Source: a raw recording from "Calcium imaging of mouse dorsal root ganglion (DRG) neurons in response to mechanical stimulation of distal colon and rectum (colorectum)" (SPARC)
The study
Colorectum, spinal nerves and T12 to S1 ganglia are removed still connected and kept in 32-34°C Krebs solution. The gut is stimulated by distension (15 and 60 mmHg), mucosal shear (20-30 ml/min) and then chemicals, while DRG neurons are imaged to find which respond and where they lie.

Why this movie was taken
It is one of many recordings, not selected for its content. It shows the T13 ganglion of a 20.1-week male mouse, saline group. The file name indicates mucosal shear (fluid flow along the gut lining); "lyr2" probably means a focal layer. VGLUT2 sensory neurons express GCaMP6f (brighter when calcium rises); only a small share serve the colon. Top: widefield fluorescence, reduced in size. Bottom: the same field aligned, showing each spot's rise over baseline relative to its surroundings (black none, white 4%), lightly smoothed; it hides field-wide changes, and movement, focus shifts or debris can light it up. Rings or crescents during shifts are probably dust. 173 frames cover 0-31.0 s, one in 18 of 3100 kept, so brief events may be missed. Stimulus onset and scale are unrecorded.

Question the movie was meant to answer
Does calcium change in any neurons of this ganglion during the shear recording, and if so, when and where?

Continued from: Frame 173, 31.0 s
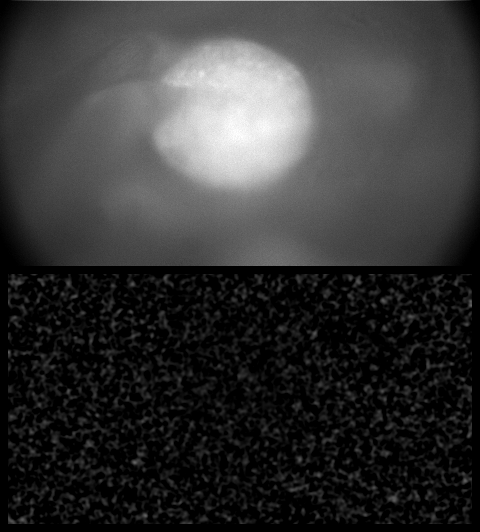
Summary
T13 sensory neurons send one axon branch to the periphery and one to the spinal cord. In DRG neurons generally, spikes reaching the soma open calcium channels, GCaMP6f brightens, and the signal fades as pumps and exchangers clear the calcium. Here most VGLUT2 neurons stayed near rest for 31 s, while about six soma-sized sites brightened by roughly 1-2%, each in a fixed place.

Two behaved slowly. A neuron at the cleft climbed from about 5 s to 1.9% at 8.3 s, declined to a plateau near half that, fell to about a fifth by 15.5 s, rose again from about 17.3 s and was at rest by 24 s. A lower-lobe neuron rose from about 18 s, peaked near 21 s and recovered by about 24.5 s. Others fired briefly: an inner neuron near 7.8, 14.8 and 26.5 s, a mid-ganglion one at 13.2 s and more weakly at 19.3 s, and a further upper one near 2.5, 4.1 and 12.6 s. An upper neuron was raised from 0.5 to about 8 s and again from 11.3 to 13 s. The ganglion did not move or lose sharpness measurably, so focus change is a weak rival.

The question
Largely yes for calcium, no for shear. Calcium probably changed in the cleft neuron (about 5 to 15.5 s and 17.3 to 24 s), the mid-ganglion neuron (12.8 to about 14.5 s, weakly 19.1 to 19.8 s), the inner neuron (7.6-7.9, 14.6-14.9 and 26.3-26.8 s), the lower-lobe neuron (about 18 to 24 s), and the upper and further upper neurons, mostly before 13 s. Weaker candidates are a spot by the upper lip (9.7 s) and a broad far-side patch (16.4 s). The 13.2 s frame shows cleft and mid-ganglion cells together; 19.3 s adds the lower lobe. The movie does not show that shear caused the rises, because flow onset is unrecorded and no repeat is identified. Blurred somata and skipped frames could hide other responders, so silent cells cannot be called insensitive.

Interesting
1. Slow and brief activity coexist. Single spikes in this kind of preparation recover within 1-2 s, and firing above about 4 Hz fuses into a smooth rise (PMC6513768). The mid-ganglion and inner events match the first, the cleft neuron perhaps the second, unless it clears calcium slowly. Mucosal colonic afferents are generally silent at rest and give brief bursts to stroking (PMC6288476), so the cleft neuron's long rise is not the expected mucosal pattern. I am confident that the time courses differ, less so of the cause. Electrical recording during timed flow, at the full frame rate, would test it.

2. The inner neuron gave three similar events at one place, about 7 and 12 s apart. Recurrence makes one real neuron likely (fairly high confidence), but spontaneous discharge and repeated drive look alike. No-flow recordings and nerve block between gut and ganglion would separate these.

3. In another recording of this layer, labelled as probable distension, the cleft, mid-ganglion and further upper sites showed no comparable rise, while a different upper neuron brightened by several percent. Shear-only responses would suit mucosal afferents, which ignore distension (PMC6288476), but cells firing spontaneously in one recording and not the other would look the same. Confidence is low. Repeated, interleaved shear and distension of the same focal plane would test it.

